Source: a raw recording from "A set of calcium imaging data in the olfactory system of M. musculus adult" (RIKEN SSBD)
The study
In vivo two-photon GCaMP imaging at several stages of the adult mouse olfactory system, comparing activity during nasal airflow (natural breathing, artificial sniffing or continuous flow) and during odors at several dilutions.

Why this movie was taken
It is one trial of a series with benzaldehyde or valeraldehyde (1:100) under periodic or continuous airflow. Here the labels indicate benzaldehyde 1:100 with continuous airflow; the odor itself may be pulsed. The cells are mitral/tufted cells, probably their dendrites in glomeruli (inferred); GCaMP variant not recorded. Both panels show the same 509 x 24 µm strip, 0.66 µm per pixel. Top: fluorescence (gray, fixed contrast, lightly smoothed). Bottom: dF/F against the mean of 47-52 s: black no change, red +30%, yellow +80%, white +150% or more, blue -25%, cyan -50%. It has a 4 µm blur and no detector offset subtraction. The 207 frames, 0.106 s apart, each average 3 scans and cover 47.0-68.8 s of a 76 s recording. Stimulus times are not recorded; onset near 54 s is inferred from sampled trials of the series. No breathing trace, motion or bleaching correction.

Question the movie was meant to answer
Does fluorescence along the strip change around odor delivery under continuous airflow, and if so where, when and with what time course?

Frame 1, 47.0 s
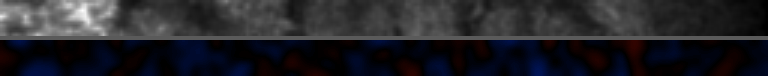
Mitral and tufted cells, the output neurons of the olfactory bulb, are at rest here, before the inferred odor onset. Each normally sends its apical dendrite into one glomerulus, where it receives glutamate from sensory axons that all carry the same odorant receptor; local interneurons there and granule cells deeper down shape its output by inhibition. Spikes and synaptic drive let calcium into the dendrites, and GCaMP reports that calcium with a lag of tenths of a second. The strip probably crosses a row of glomeruli: rounded patches of dendritic signal, roughly 30-80 µm across, are separated by darker gaps that probably hold cell bodies of interneurons or other unlabelled tissue. The patch at one end is much brighter, which could mean more GCaMP, higher resting calcium or better focus, and so does not by itself show greater activity.

Against the pre-odor mean, the dendrites show only faint, scattered rises and falls that do not follow the patches, consistent with noise around a stable baseline. Sniffing normally paces this circuit, partly because airflow itself excites sensory neurons. Continuous flow should weaken that rhythm, so the trial asks which glomeruli benzaldehyde excites or suppresses, and how long the responses last.

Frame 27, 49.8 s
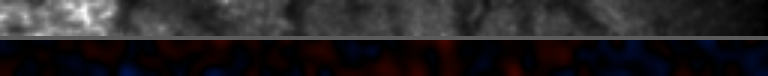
The mitral and tufted cells stay near rest before the inferred odor onset, but at least one group of glomerular tufts is briefly active on its own. At about 49.5 s the whole central group of patches rises together by about 7-8% in a single frame, ends sharply at the dark gaps on either side, and is back near baseline within about 0.2 s, while every other tuft stays flat. Because the rise fills the tufts and stops at their borders, it is probably a small spontaneous burst of shared synaptic input or spiking. It also hints that the central patches belong to one large glomerulus, or to neighbours with common input.

Elsewhere the tufts keep their shape and brightness, and their small rises and falls change place within about half a second. Near 48.2 s the central patches and the adjacent pair of tufts toward the dim end rise together by about 5%, and near 48.8 s the region with oblique processes dips by about 6%; slight tissue movement or the few photons from dim dendrites could explain these less bounded changes. No rhythm stands out, as expected if steady flow removes the periodic drive: in anaesthetised rats, continuous nasal airflow evoked no slow bulbar rhythm [PMC3027679]. These moments lie inside the baseline window and show what an odor response must exceed.

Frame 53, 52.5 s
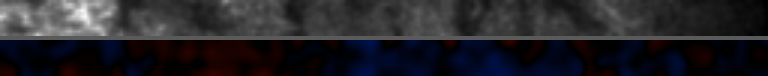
The mitral and tufted cells still show no sustained odor-like response, but their small resting fluctuations partly follow glomerular borders. The patch with oblique processes toward the faint end brightens by about 5% at 50.2-50.7 s, is back at or below baseline by 51.1 s, dips by about 8% at 52.1 s and has nearly recovered by 52.5 s, and the dim end beside it tends to move with it more weakly. The central patches dip together by about 4-5% at 51.6 s, with the dip ending near the darker gaps around them, much as they rose together at 49.5 s. The adjacent pair does not share these central events.

Sister cells in one glomerulus share sensory input and are electrically coupled, so weak spontaneous or airflow-driven input, or local inhibition, could move a whole tuft together. The independence of the central patches from the pair argues against a uniform brightness change, but slight tilt or focus shifts remain possible, especially along the oblique processes, whose resting signal is the most variable. A convincing odor response should be larger, last longer or recur in the same glomeruli.

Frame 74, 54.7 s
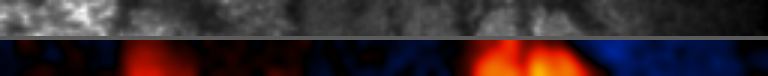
Benzaldehyde has probably now reached the nose, and mitral and tufted cells of selected glomeruli fire together. Two neighbouring dendritic patches next to the oblique processes sit near baseline at 54.4-54.6 s, then by 54.7 s their GCaMP signal is up by about 40% on average and by up to about 65% at its strongest. A patch beside the brightest glomerulus starts in the same frame, rising by about 15% on average and nearly 30% at its strongest. The tufts brighten within their own outlines, which argues for calcium entry rather than tissue movement.

The likely drive is glutamate from sensory axons whose receptors bind this odor, amplified by electrical coupling between sister cells. The brightest glomerulus and the central ones have not yet moved, so high resting fluorescence does not predict an early response; they may have other receptors, or respond later. The adjacent pair could be two glomeruli or two lobes of one, and their simultaneous start leaves both open.

The patch with oblique processes lies about 9% below baseline, which could be lateral inhibition, but it had already been sliding since about 54.0 s, so the start of this dip precedes the response.

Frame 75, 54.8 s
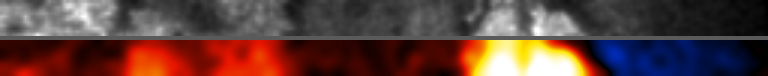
Benzaldehyde's response is still building steeply, and it is recruiting more glomeruli. In about 0.1 s the mitral and tufted dendrites of the adjacent pair go from about +40% to roughly +130% on average, with much of both tufts at +150% or more, the top of the scale. The darker gap between the two tufts persists in the raw signal. Such a steep rise suggests a strong, synchronous spike burst, with calcium entering faster than it is cleared.

The patch beside the brightest glomerulus climbs more modestly, to about +35-50%. Its neighbour toward the centre, near baseline a moment ago, jumps to about +30%, so glomeruli differ in latency as well as in whether they respond. Later, weaker recruitment probably reflects receptors with lower affinity for the odor, or slower build-up to spike threshold. The brightest and central patches rise by only about 5-10%, just above resting fluctuation.

The region with oblique processes stays about 10% below baseline beside the surging pair, which fits lateral inhibition but does not prove it, since the dip began before the pair fired.

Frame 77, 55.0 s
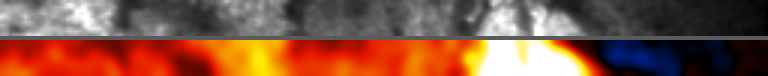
Benzaldehyde's excitation now spreads to nearly every glomerulus along the strip except those toward the dim end. Mitral and tufted dendrites join in sequence: the neighbour of the early patch beside the brightest glomerulus climbs to about +60-80% by 54.9 s and then levels off. The brightest glomerulus reaches roughly +30%, and the central patches jump last, mostly between 54.9 and 55.0 s, to about +30-50%. The earlier picture of near-unresponsive brightest and central glomeruli therefore no longer holds; they differ in latency and size.

At this fairly strong dilution, lower-affinity receptors could recruit glomeruli as odor builds up, though spread through bulbar circuits is possible. The dark gap between the central patches rises too, so some of this signal is probably out-of-focus dendrites.

The early patch beside the brightest glomerulus slips back to about +30%, perhaps through inhibition or adaptation. The pair stays off scale. The region with oblique processes remains below baseline but less so, arguing against a uniform brightness rise.

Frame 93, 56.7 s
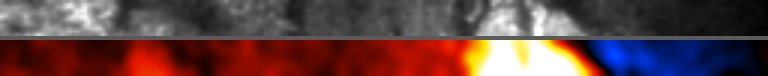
The odor response turns rhythmic: mitral and tufted dendrites of different glomeruli now burst once per cycle of about 0.6 s, at different moments within it. The early patch beside the brightest glomerulus peaks at 54.9, 55.5, 56.1 and 56.7 s, swinging between about +25-35% and near baseline. The adjacent pair peaks with it, staying off scale until 55.6 s, falling to about +80-120% at 55.9 s and 56.4-56.5 s, and rebounding between. The central patches peak near +50-80% at 55.2, 55.8 and 56.4 s, roughly 0.3 s after the pair. That resembles the delay with which they joined at onset, so the alternation is probably a fixed latency repeated on every cycle. The early patch's slip at 55.0 s was part of this rhythm.

Intervals this even suggest an external clock, most likely odor delivered in pulses, since the series uses 0.6 s artificial sniffs in its periodic trials; free breathing is less likely. The early patch's neighbour adapts fastest, from about +65% at onset to bursts of only +25-35%.

The region with oblique processes first rises briefly to about +17% at 55.5 s, then falls to about 10-25% below baseline from 55.9 s. This could be inhibition or loss of sensory drive: in other work, falls in mitral and tufted calcium nearly always accompanied less glutamate input [PMC8059884].

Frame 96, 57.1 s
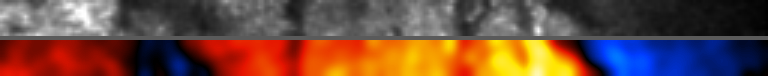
The glomeruli hand over activity within about 0.3 s, and these consecutive frames show the alternation frame by frame. The brightest glomerulus rises first, to about +25% at 56.8 s, while the adjacent pair is still off scale. By 56.9 s the central dendrites jump from about +10-20% to +40-50% as the pair begins to fall. By 57.1 s the central patches reach about +50-65%, and the pair has dropped to roughly +75-85% on average. Sensory input thus seems to reach threshold in the early patch and pair first, the brightest glomerulus next and the central ones last within each cycle.

Such a fast fall implies that spiking in the pair has nearly paused, leaving calcium clearance and GCaMP unbinding to dominate. The early patch goes from about +20% to baseline, which needs only a pause in its odor-driven firing; its deeper edge toward the neighbour dips a little below, so some inhibition of resting firing is possible.

The region with oblique processes stays about 20-25% below baseline throughout, with the dim end shallower at about 10-15%. A ripple of about 6% rides on this, highest when the pair is bright, which may be light scattered or out of focus from the pair.

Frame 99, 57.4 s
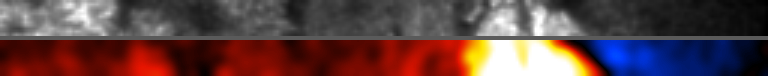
The rhythm completes its other half: mitral and tufted dendrites of the adjacent pair fire again while the central glomeruli fall quiet. The pair climbs to about +95% at 57.2 s and is largely off scale at 57.3 and 57.4 s. Its peaks near 56.8 and 57.4 s are 0.6 s apart, the same interval as in the preceding cycles and as the artificial sniff used elsewhere in this series. That match favours an imposed odor pulse over the animal's own breathing, though no stimulus or breathing trace can confirm it.

The early patch rises with the pair, from about baseline to +20-30%, so its pause was brief and its firing recovers quickly. The central dendrites sink from about +50-65% to +10-20%, consistent with less spiking and calcium clearance, with or without added inhibition. They are still elevated as the pair begins to rise, so the groups overlap rather than switch cleanly, as expected if each has its own delay after one shared pulse.

The region with oblique processes stays about 20-25% below baseline and the dim end about 10-15%, easing by only a few percent as the pair brightens.

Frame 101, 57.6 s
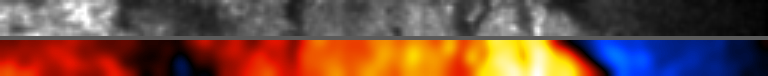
The mitral and tufted cells begin another handover in the order seen before: the brightest glomerulus leads, then the central glomeruli fire as the adjacent pair starts to fade. The brightest dendrites rise to about +25% by 57.5 s, while the central ones are still near +20-30%. The central patches then jump together to about +50-60% within one frame, as the pair comes partly back on scale, to roughly +100% on average. So steep and shared a rise suggests a synchronous spike burst, and the equal behaviour of the central patches fits one glomerulus or common input. The repeated order argues for a paced input with a fixed delay in each glomerulus rather than chance fluctuation.

The early patch falls first, from about +20% to near baseline. It may lose drive sooner than the pair, or the pair's larger calcium load may simply take longer to clear.

Central jumps at about 56.9 and 57.6 s again put the cycle near 0.6 s. The region with oblique processes stays about 20-25% below baseline.

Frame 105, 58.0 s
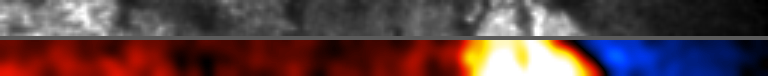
The mitral and tufted cells complete another cycle: the adjacent pair recovers as the central glomeruli fall quiet. The pair's dendrites reach a trough of about +70-75% at 57.7 s, climb at 57.8 s and are largely off scale by 57.9 s. Trough to trough (57.1 to 57.7 s) is again about 0.6 s.

The early patch follows the same phase, touching baseline at 57.7 s and regaining about +20% by 57.9 s, which argues for a brief loss of drive or brief inhibition rather than lasting adaptation.

The central dendrites fall from about +50-60% to +10-15% in some 0.4 s, slightly lower than their last trough. A decline that quick implies firing there nearly stops and the sensor unbinds calcium fast; inhibition may help. The brightest glomerulus bottoms out near 57.9 s, at about +8%, and is back to +17% at 58.0 s, leading the central glomeruli into the next cycle.

The region with oblique processes eases from about 26% to 19-20% below baseline as the pair recovers, and the dim end moves the same way by a few percent.

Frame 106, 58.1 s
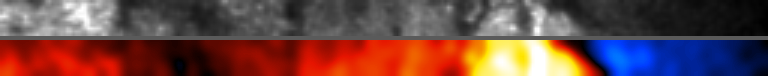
The mitral and tufted cells begin another handover, with the central glomeruli firing together as the adjacent pair starts to fade. The central dendrites jump from about +10-15% to +30-40% in one frame, starting lower than at 57.5 s and so far reaching a lower level. The brightest glomerulus, already rising at 58.0 s, reaches about +24%, keeping its lead of about 0.1 s.

The pair comes partly back on scale, at about +100-130%, except for a strip of dendrites beside the gap, which stays clipped. That strip may hold more densely packed dendrites, or cells that fire longer on each pulse. The early patch slips from about +17% to +10%.

This jump falls slightly earlier in the central rise than the one caught at 57.6 s, which makes the interval look short. The central peaks themselves recur every 0.57-0.62 s, a scatter of less than one frame. Timing so regular fits fixed odor pulses better than breathing, although it cannot exclude a very steady breath.

The region with oblique processes stays about 20-25% below baseline.

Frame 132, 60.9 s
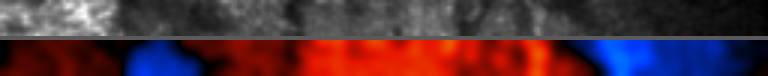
Benzaldehyde keeps driving the mitral and tufted cells at the same 0.6 s pace until about 60.6 s, and the fast response then begins to collapse. The adjacent pair bursts at 58.6, 59.2, 59.8 and 60.4 s, its peaks and troughs sagging slowly (troughs reach about +50-60%), while the central glomeruli fire about 0.3 s after each and, in the last two cycles, peak slightly higher at about +60-75%. Adaptation therefore differs between glomeruli: the pair weakens somewhat, the early patch's neighbour is down to about +20%, and the central group does not tire. Different receptors, or different balances of excitation and inhibition, could explain this.

The pair's last burst is at 60.4 s and the last central one at 60.6 s. By 60.9 s the pair has fallen to about +20% and the central dendrites are dropping through about +30%. Ten bursts, or about 6 s, have passed since onset, a round number that points to the odor ending, although adaptation could contribute.

The early patch falls to about 15% below baseline, undershooting further than in any earlier pause. The region with oblique processes is still about 26% below baseline as the pair collapses, so inhibition that follows the pair's firing within a tenth of a second is unlikely; slower inhibition or reduced sensory drive fits better.

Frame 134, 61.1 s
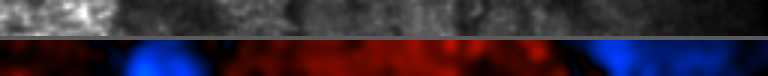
The mitral and tufted cells of both groups now go quiet together, instead of the adjacent pair firing again as the central glomeruli decline. The central dendrites fall from about +30-35% to +15% in roughly 0.2 s, most steeply in the first 0.1 s. The pair sinks from about +20% to +5%, leaving one small dendritic spot slightly higher. On the 0.6 s rhythm the pair's next peak was due at about 61.0 s and it does not come. After ten evenly spaced bursts this is most likely the end of the odor pulses, though one missed beat alone cannot exclude failure of the receptors.

The brightest glomerulus slips toward baseline without leading a new burst. The early patch deepens from about -15% to -20% on average, and to about -25 to -30% at its core, and has not recovered as it did at 57.2 s. This fits inhibition, an afterhyperpolarisation or lost resting drive unmasked when its excitation stops, though a focus shift remains possible.

The region with oblique processes has begun to recover, from about 26% to 18% below baseline. Its suppression thus eases within tenths of a second of the excitation's end, which ties it to the odor.

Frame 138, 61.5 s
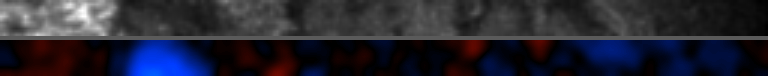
Excitation by benzaldehyde has subsided: mitral and tufted dendrites in the central glomeruli and adjacent pair return almost to pre-odor calcium. The central patches fall from about +15% to near baseline, mostly by 61.3 s, and the pair settles around zero except for two small spots in or beside it at roughly +10%. The pair has now been silent since its last burst at 60.4 s, nearly two cycles, and every other glomerulus stopped with it, so withdrawal of the odor is far likelier than a delayed burst.

The early patch stays about 20% below baseline, and about 25% at its core, while its neighbours rest, so its suppression is local. Post-excitatory inhibition or an afterhyperpolarisation could silence its resting firing, or its sensory axons could be releasing less glutamate than at rest; a local focus shift is not excluded.

The region with oblique processes climbs from about -18% to about -7%, and the dim end with it from about -11% to -5%, mostly by 61.3 s. This recovery trails the pair's fall by a few tenths of a second, which favours odor-linked suppression over steady focus drift.

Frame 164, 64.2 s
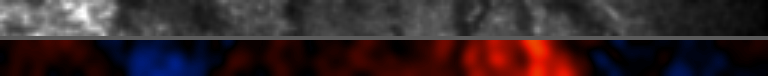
Mitral and tufted dendrites of the adjacent pair become active again, but as a slow, weaker after-response rather than the fast bursts seen earlier. Calcium starts to climb at about 61.9 s, within roughly a second of the fast response ending, and reaches about +20% by 63.5-63.8 s, then levels off. A narrow band of dendrites beside the gap leads, reaching about +35-40% and standing out in raw fluorescence. It begins where one of the small spots lay at 61.5 s, and it is the strip that stayed brightest between bursts during the odor. The band may belong to a few cells rather than the whole glomerulus.

The climb shows no 0.6 s ripple, so whatever sustains it is not pulsed. Lingering odor, rebound from inhibition or slow synaptic currents could do so; in other work some glomeruli kept receiving glutamate that decayed only slowly after the odor ended [PMC8059884]. Slight focus drift could add to the band's signal.

The early patch recovers from about -20% to -8%, a matter of seconds, fitting slow inhibition or an afterhyperpolarisation wearing off. The central dendrites dip to about -8% near 62.4 s and end only weakly positive, so re-excitation is selective. The region with oblique processes hovers near baseline, apart from a brief rise of about 12% at 63.5 s.

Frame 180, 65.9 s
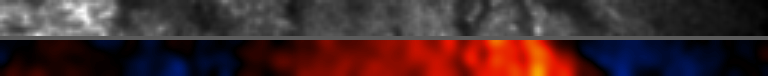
Mitral and tufted dendrites in the adjacent pair deepen their slow after-response, and the central glomeruli now join it. The pair climbs gradually from about +20% to +25-35%. The narrow band beside the gap stays ahead, at about +50% on average and up to +65% at its strongest point. The central dendrites go from about +5-10% to +15-25%, mostly after 64.8 s, so re-excitation extends to a second group several seconds after the first.

Both groups rise together over more than a second, unlike the earlier alternation, and no 0.6 s bursts ride on the rise. This suggests sustained, unpaced firing, perhaps from lingering odor, slow synaptic currents or easing inhibition; under continuous airflow nothing rhythmic is left to time it once the odor pulses stop. Slow focus drift could contribute, but the tufts keep their outlines.

The region with oblique processes, slightly above baseline at 65.1 s, dips to about -10% at 65.4 s and then wavers between about -1% and -7%. That is little more than its resting flicker, so it is weak evidence for renewed inhibition. The early patch recovers a little further, to about -5%, while the brightest glomerulus shows no lasting change.

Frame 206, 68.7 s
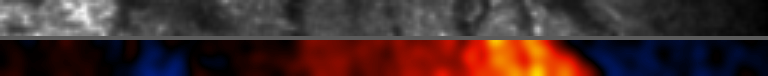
Mitral and tufted dendrites of the adjacent pair keep accumulating calcium, while those of the central glomeruli level off, so the after-response plateaus in one group and still creeps up in the other. The pair goes unevenly from about +25-35% to +30-50%. The narrow band reaches about +70-80% near one edge by 66.4 s and then holds. By 68.7 s much of one tuft approaches the band's level, suggesting that more of the glomerulus is joining.

The central dendrites hover around +15-25%, slightly higher at 67.3-67.7 s, and the large alternating bursts do not return in any frame. About 14 s after the inferred onset, this fits prolonged weak firing that is no longer paced, from lingering odor or slow synaptic currents. Slow focus drift could add to it, although the brightest glomerulus, which would be sensitive to focus, stays at baseline.

The region with oblique processes flickers between about +3% and -5% while the pair is strong, which weakens the case for odor-linked inhibition in this late phase. The early patch has nearly recovered, wavering between about -2% and -9%.

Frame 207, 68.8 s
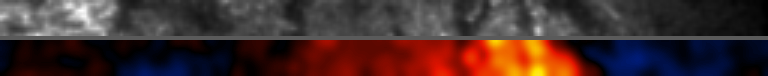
The mitral and tufted cells did not visibly change in this last 0.1 s. The adjacent pair holds its after-response at about +35-50%, with the narrow band still near +70-80% at its strongest, and the central glomeruli stay at about +15-25%. The dip of about 8% in the region with oblique processes and the shallow one around the early patch are no larger than earlier flicker. A burst at its onset would have lifted a whole tuft steeply within one frame, as at 54.8 s, so this looks like steady weak firing balanced by calcium clearance.

The record therefore ends with calcium still raised in the pair and central glomeruli, about 14 s after the inferred onset and nearly 8 s after the fast bursts subsided. Lingering odor or slow synaptic currents could sustain it. Without stimulus times or an odor measurement these cannot be separated from each other, nor slow focus drift fully excluded.

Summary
Mitral and tufted cells collect odor input in glomeruli, each normally fed by sensory axons carrying one receptor type, while local interneurons shape their output by inhibition. GCaMP reports the resulting dendritic calcium with a lag of tenths of a second. Before the odor the dendrites showed only small fluctuations, including a brief rise of about 8% confined to the central patches at 49.5 s. By 54.7 s an adjacent pair of tufts and a patch beside the brightest glomerulus were responding; the pair passed +150% within about 0.2 s, and the central glomeruli joined by 55.0 s.

Activity then ran as ten bursts, one every 0.6 s, until 60.6 s. In each cycle the early patch and pair led, the brightest glomerulus followed by about 0.2 s and the central group by about 0.3 s. Excitation was gone by 61.5 s, leaving the early patch about 20-25% below baseline. A slower after-response without that rhythm began near 61.9 s in the pair and later in the central group, ending at about +35-50% and +15-25% at 68.8 s.

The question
Yes: fluorescence changes along nearly the whole strip. Rest gives way to a strong, unequal rise at 54.7-55.0 s, largest in the pair, where the raw signal suggests roughly +190% although the display clips at +150%. The time course is a steep onset, about 6 s of regular 0.6 s bursts with glomerulus-specific delays, near-return to baseline at 61.5 s and a slow second rise. The region with oblique processes falls by about 20-25% and the dim end by about 15% during the bursts, after a brief rise at 55.5 s. A repeat trial of this odor and airflow shows the same ten bursts, order, suppression and after-response from a restored baseline, so cumulative drift is an unlikely cause. Continuous flow leaves no 0.6 s rhythm before or after the bursts, whereas a periodic-flow trial in a different strip has one throughout; the rhythm here is therefore probably imposed by odor pulses. Stimulus times are not recorded, so true latency and odor end stay inferred.

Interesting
1. Each glomerulus keeps its own delay through ten cycles. The central group lags the pair by about 0.2 s at onset and 0.3 s later, so the apparent alternation is probably latency, not mutual inhibition. Glutamate input to mitral and tufted cells itself varies in latency between glomeruli [PMC8059884]. Timing is well supported, its cause is not. Record odor concentration, change the pulse interval to see whether delay or phase is kept, and image glutamate.

2. Adaptation and suppression are local. The early patch's neighbour drops from about +65% to +20%, the pair sags slightly and the central group does not tire. The early patch undershoots and recovers over seconds, whereas the oblique region recovers within about half a second of the odor response ending, which suggests two mechanisms. Reduced sensory glutamate is as plausible as inhibition [PMC8059884]. Confidence is high for the time courses, low for the causes. Image glutamate with a calcium-independent reference, with and without GABA blockers.

3. The after-response is unpaced and led by a narrow dendritic band. Lingering odor or slow synaptic currents in a few cells could sustain it. Confidence is high for the rise, low for the mechanism. Measure odor clearance, image sensory terminals together with sparsely labelled mitral and tufted cells, and record for longer.

